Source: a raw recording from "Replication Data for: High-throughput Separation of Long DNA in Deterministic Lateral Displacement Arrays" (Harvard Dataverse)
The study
The authors drive stained DNA of different lengths by pressure through PDMS micropillar arrays whose rows are slightly shifted, so that objects above a critical size should be bumped sideways while smaller ones follow the flow. They vary DNA length, concentration, flow speed and array geometry. There are no cells or enzymes; motion is passive.

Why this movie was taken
It is one of a pressure series comparing two devices with similar calculated critical diameters but different row shifts (1/50 and 1/20). This is device 2 (1/20, pillar pitch about 12 µm), outlet region, at 1.7 mbar, listed mean speed about 40 µm/s (inferred). Purified phage T4 DNA (166 kbp), 2.3 µg/mL in 0.9x TE plus Pluronic, enters along one side beside DNA-free buffer. Grey is widefield fluorescence of YOYO-stained DNA; pillars are unstained. Flow runs bottom to top (inferred). 40x, about 0.4 µm/pixel (inferred), field about 205 µm. 220 consecutive frames, 51.7 ms apart, 50 ms exposure, 54.28–65.61 s of a 120 s recording; flow start unknown. Smoothed, fixed contrast, gamma 0.7; the inlet is not shown.

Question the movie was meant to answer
Where across the outlet does long DNA travel in this array at this flow speed?

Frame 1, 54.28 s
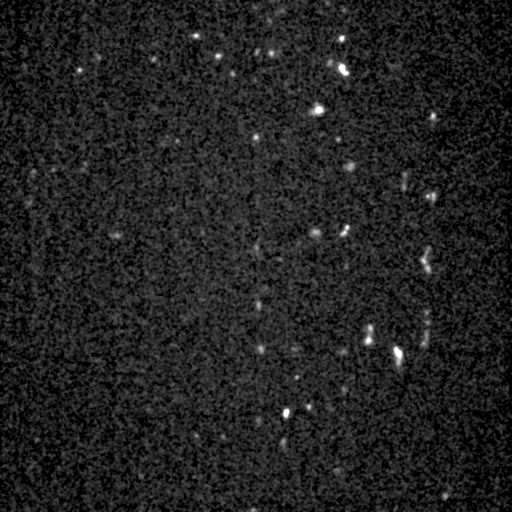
The system is purified T4 phage DNA, 166 kbp per molecule, carried by pressure-driven flow through unstained pillars. At rest, such a chain is known to form a loose coil a few micrometres across, far shorter than its contour of more than 50 µm; shear and extension between pillars can pull it open, and entropic elasticity draws it back. In deterministic displacement, a coil that behaves as larger than the critical size is bumped along the shifted rows, while smaller or deformed ones follow the flow. The experiment asks which behaviour wins at this speed, read from where DNA crosses the outlet.

The pillars are too faint to see in one frame, but averaged light outlines them: rows about 12 µm apart fill the field from wall to wall and end about 35 µm short of the top, where the gaps open in pairs into wider channels between long posts.

The DNA is dilute enough to resolve as separate objects, most of the bright ones in the centre and right-hand part of the array, with only sparse, faint ones to the left. Toward the right several are stretched or bent over roughly 10–14 µm, well beyond the 2 µm of blur expected at the mean speed, so flow or pillar contact is probably deforming them. Several line up in lanes about one pillar pitch apart, the spacing of the gaps. The brightest may be clumps or overlapping molecules, the faintest fragments or out-of-focus coils. One frame cannot separate moving from stuck DNA, nor show displacement.

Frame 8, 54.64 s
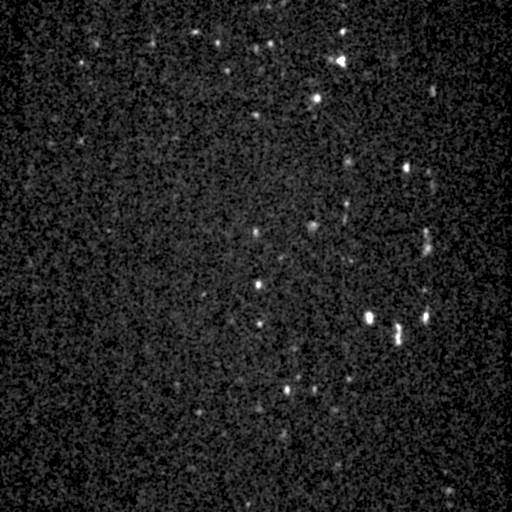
The DNA is being carried through the array, repeatedly stretching and compacting as it goes. Most tracked molecules advance about 7–10 µm in 0.36 s, roughly 20–28 µm/s, and their shared upward motion supports the inferred flow direction. Others creep only 1–5 µm. These lie mainly in two places: beyond the last pillar row, where the wider channels should slow the flow, and in the slack space between one pillar and the next in the same column.

Neighbouring molecules change shape out of step. In the rightmost bright lane, a faint strand about 15 µm long gathers within about 0.25 s into a short, bright body midway between two rows: its rear catches up while its front barely advances. Flow slowing as it leaves the narrow gap would compress it this way, with entropic recoil helping; recoil alone would probably be slower for a chain this long. Meanwhile, a compact molecule one lane over extends to about 8 µm, so effective size keeps varying.

Lanes hold, but one row's expected shift, about 0.6 µm, is too small to distinguish bumping from following here.

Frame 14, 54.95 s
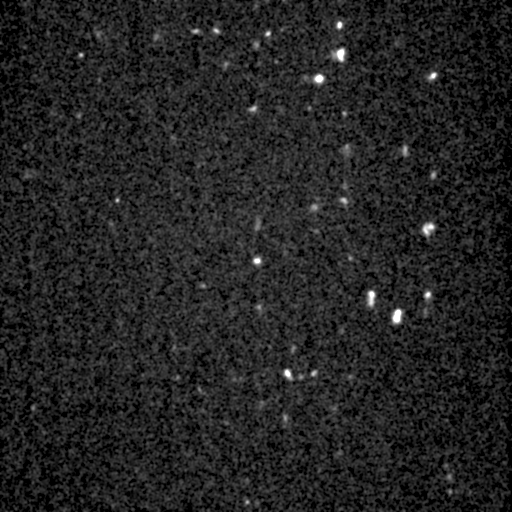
The flow is opening and gathering the coils in step with the pillar rows. Two of the brightest molecules, in neighbouring lanes, swap shape as each advances about 8 µm: the compact one lengthens to about 7 µm while its neighbour shortens from about 9 to 6 µm. A third, in the rightmost bright lane, passes from compact to drawn out, trailing a faint tail. All three are compact at about the same level, midway between two rows, and drawn out as they pass through a gap. This fits the alternating flow: DNA moves at about 30 µm/s level with the pillars and about 10 µm/s between rows. That explains the out-of-step shapes noted earlier.

Farther along that lane, a roughly 10 µm molecule folds between rows: its front nearly stalls while its rear moves up beside it, leaving a bright hook. Slowing flow or pillar contact probably buckled it; recoil alone would not readily produce this bend.

A few objects near the top barely advance because they have already left the pillars for the wider outlet channels. Lanes persist, but travel of less than one row still cannot reveal bumping.

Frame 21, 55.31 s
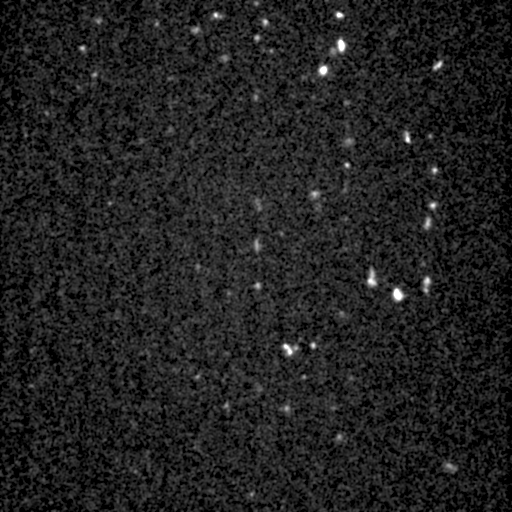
The flow is taking the chains through another stretch-and-gather cycle as they pass the pillars. The bright neighbours swap shape again: one gathers, then sends out a narrow leading end until it spans about 9 µm, while the other lengthens to a similar span and then compacts. They and the rightmost bright molecule are again compact within a few micrometres of the same level, supporting deformation set by position among the pillars.

The hook opens out and ends as two spots about 7 µm apart. The chain has probably been pulled straight again, although its earlier fold could instead have been two overlapping molecules.

Lower down, two molecules in adjacent lanes pass on either side of a faint spot that briefly seems to bridge them. They move on and the spot stays behind, parked between two pillars of one column, so it is separate DNA rather than a chain draped across both lanes.

The slow objects near the top keep creeping along the outlet channels. One of them, on the right, slants outward by about 3 µm as its gap opens into a channel, so this says nothing about bumping.

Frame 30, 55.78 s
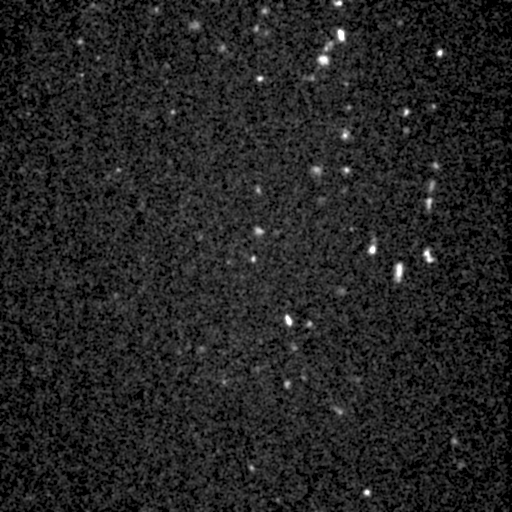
The flow has carried several chains about one pillar row, and their stretch-and-gather cycle repeats with it. One of the bright neighbours advances about 12 µm, gathers midway, then again shows a dense rear with a faint leading end, much as it began. The other, compact at first, extends to about 8–9 µm near the level where its neighbour was earlier extended. This strengthens the case for deformation set by position in the array.

Farther along, the former hook pays out a faint strand between its two spots and becomes nearly continuous over about 12 µm. One unfolding molecule is now likelier than two overlapping ones. Lower down, the bent DNA straightens and compacts within one row, while a faint spot stays behind between two pillars of one column, so it is separate DNA held in slack fluid. In the lane to its right, a brighter molecule also leaves the stream and stalls between rows.

The bright pair in the outlet channel near the top still creeps, only about 4 µm. The first bright neighbour's net sideways shift, about 0.2 µm, is too small to distinguish bumping from lane-following.

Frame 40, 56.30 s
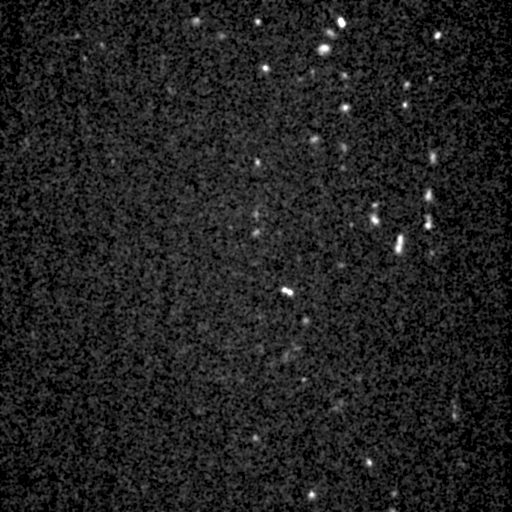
The flow carries the bright neighbours through another pillar row, about 11–12 µm in 0.52 s (22 µm/s), and both return nearly to their starting shapes: one shortens from about 9 µm to a compact body, then lengthens again, while the other gathers and again sends out a leading end. This row-by-row repetition fits flow-driven deformation better than random coil fluctuations.

The former hook's strand resolves into two compact spots whose separation grows from about 11 to 15 µm without a visible bridge. Its front runs into a slow spot already sitting ahead in the lane, and the two move on as one brighter body. Two molecules now look likelier than the single unfolding chain I favoured, although a thin connecting strand could be too dim to see. The bent molecule behind opens into a faint strand, then gathers forward, leaving a dim spot that may be separate DNA.

Lower in the centre, a molecule thins briefly, then turns crosswise between rows, probably as diverging flow spreads it sideways. Bright neighbours shift sideways by 1 µm or less, so bumping remains unresolved.

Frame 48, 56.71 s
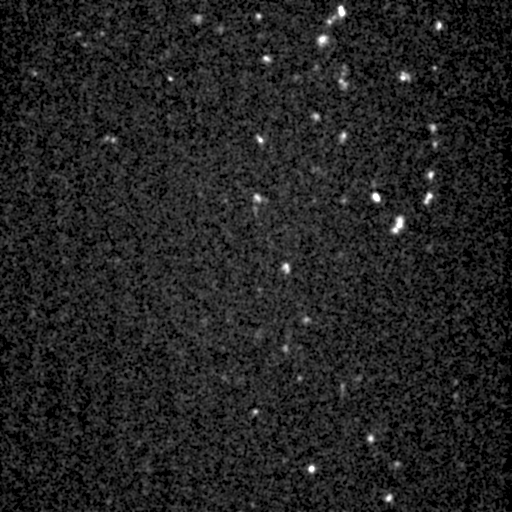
The flow slows sharply past the last pillar row, and DNA bunches as it arrives there. In the second-rightmost bright lane, the front of two spots advances about 3 µm while the rear covers about 11 µm, closing an 8 µm gap into one broader body. Nearly all DNA beyond this level, in every lane, moves only about 1–5 µm, while bright molecules behind advance 8–10 µm. The shared drop fits the narrow gaps opening in pairs into wider outlet channels, where the same flow has more room.

Among the pillars, the bright neighbours repeat their cycle: one compacts then opens a short tail, while the other absorbs its leading end. The crosswise molecule turns back lengthwise, so its spreading was transient.

The former hook's spots separate to about 19 µm without a visible bridge, still favouring two molecules. At least four objects in the lower centre stay put, one of them fairly bright. All sit midway between rows, beside or behind a pillar, so slack fluid there is probably holding them. Sideways displacement remains unresolved.

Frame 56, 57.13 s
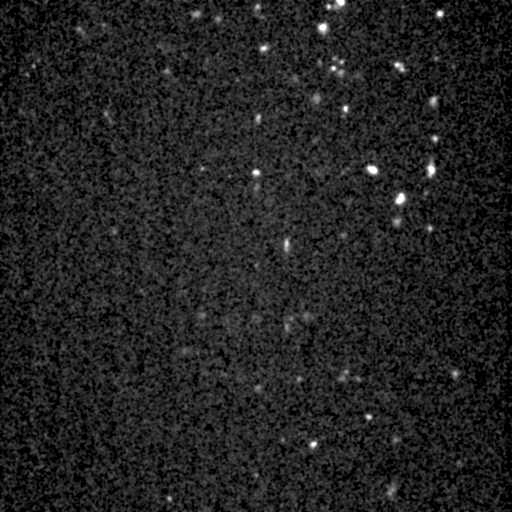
The flow draws one of the bright neighbours apart and gathers DNA in other lanes. This two-lobed body lengthens to about 9 µm, then becomes a bright front and a dimmer, lagging body, still about 9 µm apart with no visible bridge. They may be two overlapping molecules shearing apart, or one chain with a strand too thin to see. The other neighbour advances about 11 µm and absorbs its leading spot.

In the rightmost lane, the former hook's rear spot nearly stalls while the molecule behind it stretches into a visible strand and gathers up against it, probably two molecules meeting. The hook's front is now about 27 µm ahead, further favouring separate molecules.

DNA in three lanes ends compact at the same level, again tying gathering to row position. In the centre, a molecule briefly spreads crosswise into an arc, then thins lengthwise. Near the top, most DNA advances only 3–5 µm, supporting slower flow there. Bumping remains unresolved.

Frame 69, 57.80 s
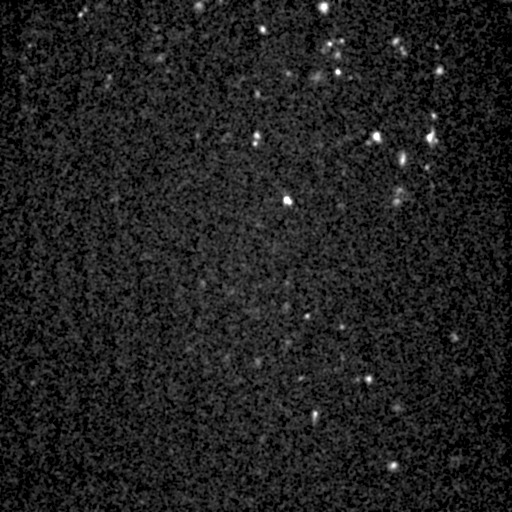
The row-by-row flow is opening and closing the gaps between separate DNA objects as well as deforming individual chains. In the centre-left lane, two spots advance about 13–15 µm while their spacing goes from about 6 µm to 3.5, back to 6, and then to 3. Since they look unconnected, alternating fast and slow flow explains this better than coil elasticity. A central molecule goes from elongated to compact twice over about 18 µm, matching the row spacing.

In the rightmost bright lane, the front spot nearly stalls while the bright body behind closes in, with a strand visible between them; the front then moves on. They may be one long chain or two overlapping molecules, so the "two molecules meeting" reading is less secure.

Beyond the last row, most DNA covers about 8 µm, against 13–18 µm among the pillars, supporting slower flow there. At least four lower-centre objects still sit between rows, beside or behind a pillar. One of them has drifted sideways by about 3 µm back toward its lane, so being held in slack fluid is likelier than being stuck to a surface. Sideways shifts among moving DNA range from almost none to about 3 µm, so local flow curvature still obscures any bumping.

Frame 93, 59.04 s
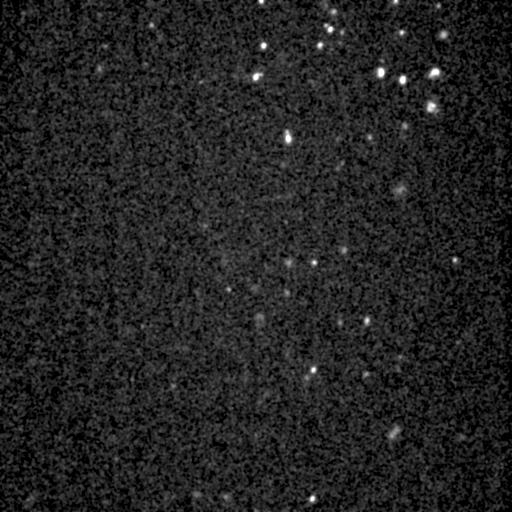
The flow carries the DNA about two pillar rows, and one bright central body completes two stretch-and-gather cycles as it advances 25 µm. It is drawn out and dim at two levels about 12 µm apart, each level with a pillar row, further tying deformation to the gaps.

In the centre-left lane, the paired spots merge, stretch into a dim rod and regather as one body. I called them unconnected; one chain or entangled molecules now seems likelier. In the rightmost bright lane, a strand about 17 µm long links the front spot to the body behind, then gathers into two compact bodies about 13 µm apart; one chain or two remains open.

A fairly bright molecule that had sat between two rows for over 2 s slips back into its lane and moves on at normal speed, so it was held, not stuck. A faint, diffuse object on the right creeps only 4 µm between two rows while its partner covers 26; similar slack fluid beside a pillar is likelier than the floor or ceiling.

The central body and one farther right, which travels 31 µm, shift sideways by about 0.2 µm. Both simply keep to their gap columns. The central columns run nearly straight over this stretch instead of slanting by 1/20, so the small shift neither favours nor excludes bumping.

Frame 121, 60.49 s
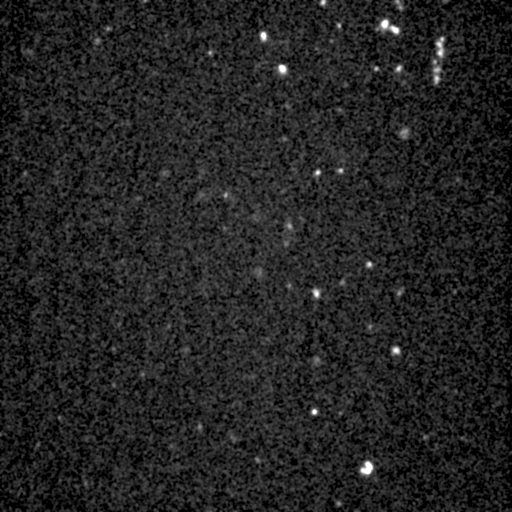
The flow slows individual chains as they leave the last pillar row, confirming the earlier reading. The bright central body covers about 28 µm but falls from roughly 29 to 12 µm/s, ending compact after another stretch. A fainter molecule to its right slows similarly. Ahead, two compact bodies converge from about 9 to 4 µm apart, because their neighbouring gaps open into the same outlet channel.

In the rightmost bright lane, the two bodies become a beaded strand 16–20 µm long that persists for over a second while advancing only 10–13 µm. For much of that time its front is in the outlet channel while its rear lags just upstream of the last row, with DNA visible through the gap. This favours a linked chain or entangled molecules held open across that gap.

A faint object that had been parked between two pillars of one column drifts out into the lane on the other side from where it came and resumes normal speed, so DNA can occasionally change lanes through this slack space.

Upstream, an exceptionally bright object enters, splits into two lobes about 7 µm apart and regathers, possibly a clump.

Two mid-field neighbours advance 32–36 µm and shift about 1.4 µm toward each other, but each stays in its own gap column, so this is wandering within a lane, not bumping.

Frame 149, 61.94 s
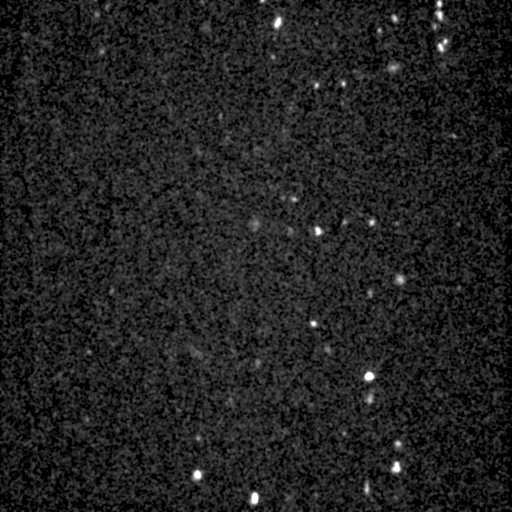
The flow is pulling the exceptionally bright object apart, so it was probably a clump. Over about 37 µm it gathers, sends out a curved strand beside a separate spot, then resolves into a bright front and a dimmer rear that stay 9–10 µm apart. In the rightmost bright lane, now in the outlet channel, the beaded strand likewise opens a roughly 6 µm gap ahead of a compact rear body, weakening the single-chain reading.

A bright central molecule stretches twice, about 13 µm apart, again matching the row spacing. To its right, two faint molecules advance 35 µm side by side, about one lane apart. A compact molecule lower down overtakes a diffuse object that creeps only 4 µm along the flow while drifting about as far sideways, out of the lane and into the space between two pillars. Slack fluid there, rather than the floor or ceiling, is probably what slows it.

The faster DNA keeps to its gap columns, with sideways shifts of no more than 1.6 µm, so this travel does not test bumping. Two bright objects enter farther left than most earlier ones; bright DNA therefore isn't confined to the centre-right lanes.

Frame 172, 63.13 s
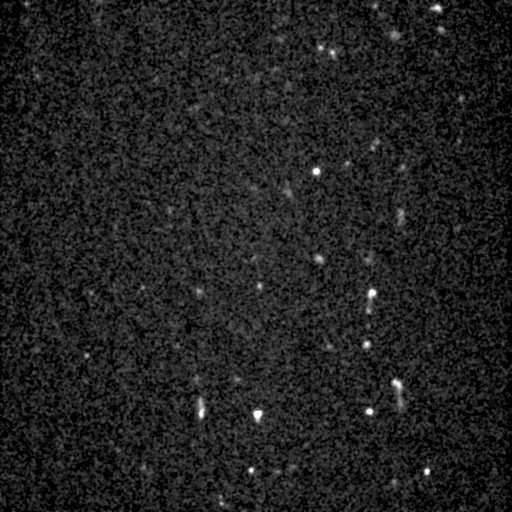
The flow keeps pulling apart the two parts of the former bright clump, whose gap widens from about 9 to 20 µm with no lasting visible bridge, further favouring separate DNA. The front repeatedly elongates and regathers over 33 µm. In the next lane outward, two bodies 9 µm apart do the reverse: the rear catches up, they merge, and the DNA then draws out into a bright head with a faint tail.

Behind the clump, a molecule nearly halts midway between two rows and spreads crosswise into an arch about 5 µm wide, then recompacts and moves on. Its middle leads and its ends trail, so diverging flow is likelier than hooking around a pillar, which would hold the middle back.

Near the top, two molecules slow to about 10–13 µm/s and converge from 11 to 5 µm apart as their adjacent gaps feed one outlet channel, as for an earlier pair. In the centre, another molecule that had been parked between rows for well over a second rejoins its lane.

Several faster molecules shift right by 1–2 µm while others shift almost none. All stay in their gap columns, and the right-hand columns themselves lean outward here, so these shifts do not show bumping.

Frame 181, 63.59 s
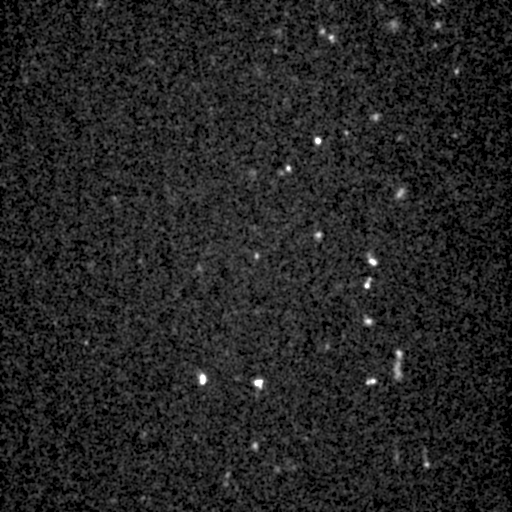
The flow now works on what was the leading part of the bright clump. Over 0.46 s its tail catches up, the DNA bends into a curve, most of the brightness passes to the rear, and it ends as two bodies about 9 µm apart. No bridge is visible, so the clump may have held at least three molecules, though a thin strand could still join them. In the next lane outward, the head-and-tail molecule folds into a hook, gathers, and draws out again into a strand of about 10 µm.

Several chains spread crosswise at levels about 24 µm apart in the clump's lane, two pillar pitches, which suggests that the diverging part of each row widens them, as with the earlier arch. Near the entry on the right, a compact molecule pays out a leading strand of about 8 µm while its bright rear advances only 2–3 µm, perhaps held briefly by a pillar or slow fluid.

The converging pair near the top still creeps at about 13 µm/s, half the speed of DNA among the pillars. One row of travel cannot resolve bumping.

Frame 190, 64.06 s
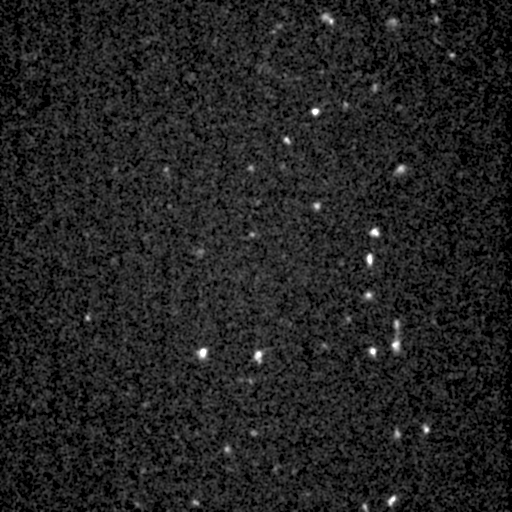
The flow carries most of the DNA through roughly one more row (10–12 µm), and its alternating convergence and divergence nearly resets several chains. The leading body from the former clump goes from crosswise to lengthwise and back; its follower opens to about 5 µm, then gathers at its front. They remain about 10 µm apart with no visible bridge, still favouring separate DNA. In the next lane outward, the strand shortens and bends, then reopens to about 10 µm with most of its DNA at the rear.

The two bright molecules farther left are mutually out of step: one lengthens while the other spreads into an arch, then draws out and compacts.

Near the entry, the bright rear I thought might be held catches up within 0.2 s, so any hold was brief. A neighbour gathers at nearly the same level.

Near the top, the slow pair closes from about 5 to 3 µm at 12–15 µm/s, consistent with leaving the pillars. Bumping remains unresolved over one row.

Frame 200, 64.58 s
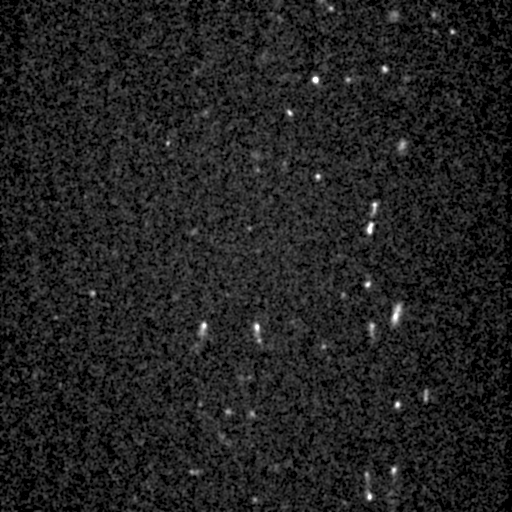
The row flow is spreading chains crosswise and then drawing them out lengthwise, most clearly in the two bright molecules farther left. Midway between two rows, the inner one briefly opens into a ring about 4 µm wide with a dim centre, becomes an arch and then a head with a trailing tail, all within about 10 µm. The ring was probably the chain looped out by diverging flow. Its neighbour lengthens without looping, so starting shape or lateral position in the gap probably matters too.

In the former clump's lane, the leading DNA likewise spreads and thins while its follower closes from about 11 to 5 µm; they nearly touch, then part to about 8 µm. Separate DNA remains likelier. A compact body behind advances only 4–5 µm, perhaps in slower fluid. In the next lane outward, the strand's rear catches up before it reopens to about 10 µm.

Near the top, a molecule drifts outward about 4 µm over 7 µm of travel as it leaves the last row and its gap opens into the middle of an outlet channel. Channel geometry, not bumping, explains that slant.

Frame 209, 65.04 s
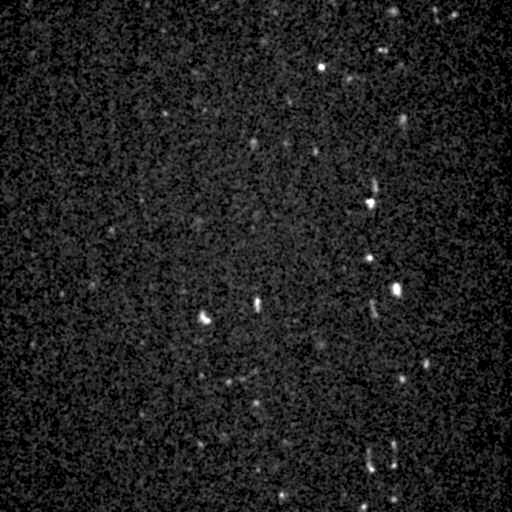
The flow gathers two chains at one row level but releases only one, so position along the array does not fully set their behaviour. The two bright molecules farther left start level, and both pull in their tails. The inner one then speeds up and draws out lengthwise, covering about 10 µm overall, while the outer advances only about 4 µm and ends bent and partly crosswise. It probably lies in slow fluid near a dividing streamline or touches a pillar.

In the former clump's lane, the leading bodies again nearly touch; the rear compacts as the front stretches and dims, leaving about 7 µm between them. In the next lane outward, the rear catches up, gathering a strand from about 10 to 5 µm. Near the entry, a chain shortens and reopens to about 9 µm within one row.

Near the top, a compact molecule ends as two spots side by side, about 2 µm apart, perhaps one chain spread crosswise. Bumping remains unresolved.

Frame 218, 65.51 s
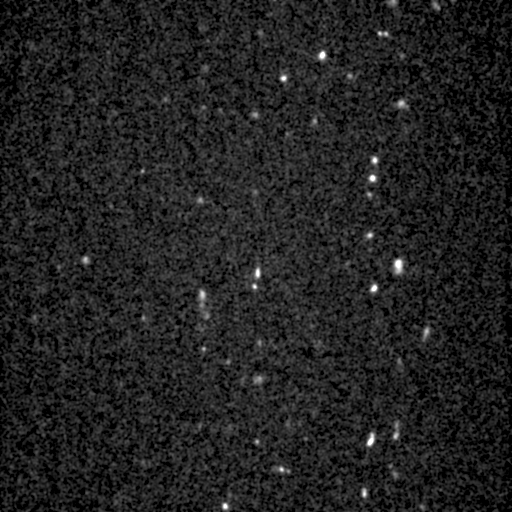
The flow now draws out the bright molecule that had lagged on the left: its front advances about 9 µm while its rear moves only about 2 µm, leaving a dim body roughly 11 µm long. Its hold was therefore temporary, and a rear caught in slow fluid or against a pillar while faster flow pulls the front is the likeliest explanation. Its inner neighbour covers a full row, first gathering, then opening into two spots about 5 µm apart.

In the former clump's lane, the leading strand compacts and the body behind it sheds a dimmer spot, so three spots now travel about 7 µm apart. Near the entry, two neighbouring strands shorten as they advance, the clearer one because its rear catches up.

Farther left, two chains spread crosswise about 36 µm apart, three pitches, again tying spreading to row position. Near the top, the side-by-side spots stay 2 µm apart while moving at 14 µm/s, so two molecules are now as plausible as one spread chain. Bumping remains unresolved over one row.

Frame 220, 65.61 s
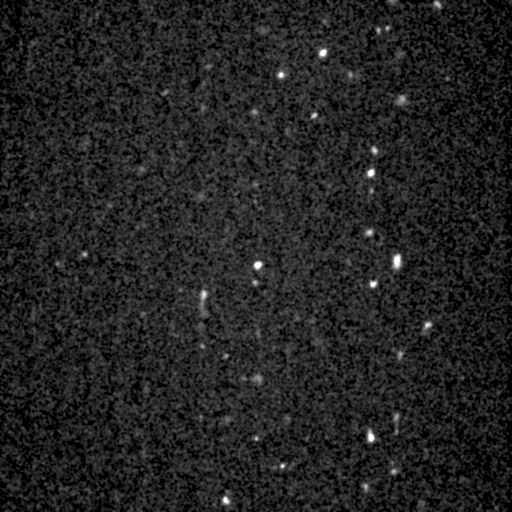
The flow is moving DNA at different speeds depending on where it sits between rows, which opens gaps between neighbours. In the former clump's lane the three spots cover about 4, 2 and 1.5 µm in 0.1 s, front to rear. Both gaps widen, to about 9 and 7.5 µm, and the front dims slightly as it speeds up. Since such gaps have reopened and closed before, this says little about whether the spots are linked.

Farther left, the inner molecule gathers into a bright head, leaving a dimmer spot 7 µm behind. Its outer neighbour's front has stopped advancing while the strand narrows behind it, so its release is uneven. Near the entry, one strand lengthens from about 5 to 7 µm as its front runs ahead.

In the outlet channel near the top, the side-by-side spots part from about 2 to nearly 4 µm without a visible bridge. Two molecules are favoured, though the channel is straight there, so diverging flow is not an obvious cause, and the step spans only two frames.

Across the movie, bright DNA travels mostly in the right half of the array, deforms once per row and almost always keeps its gap column. Because those columns hardly slant in this stretch, bumping stays unresolved.

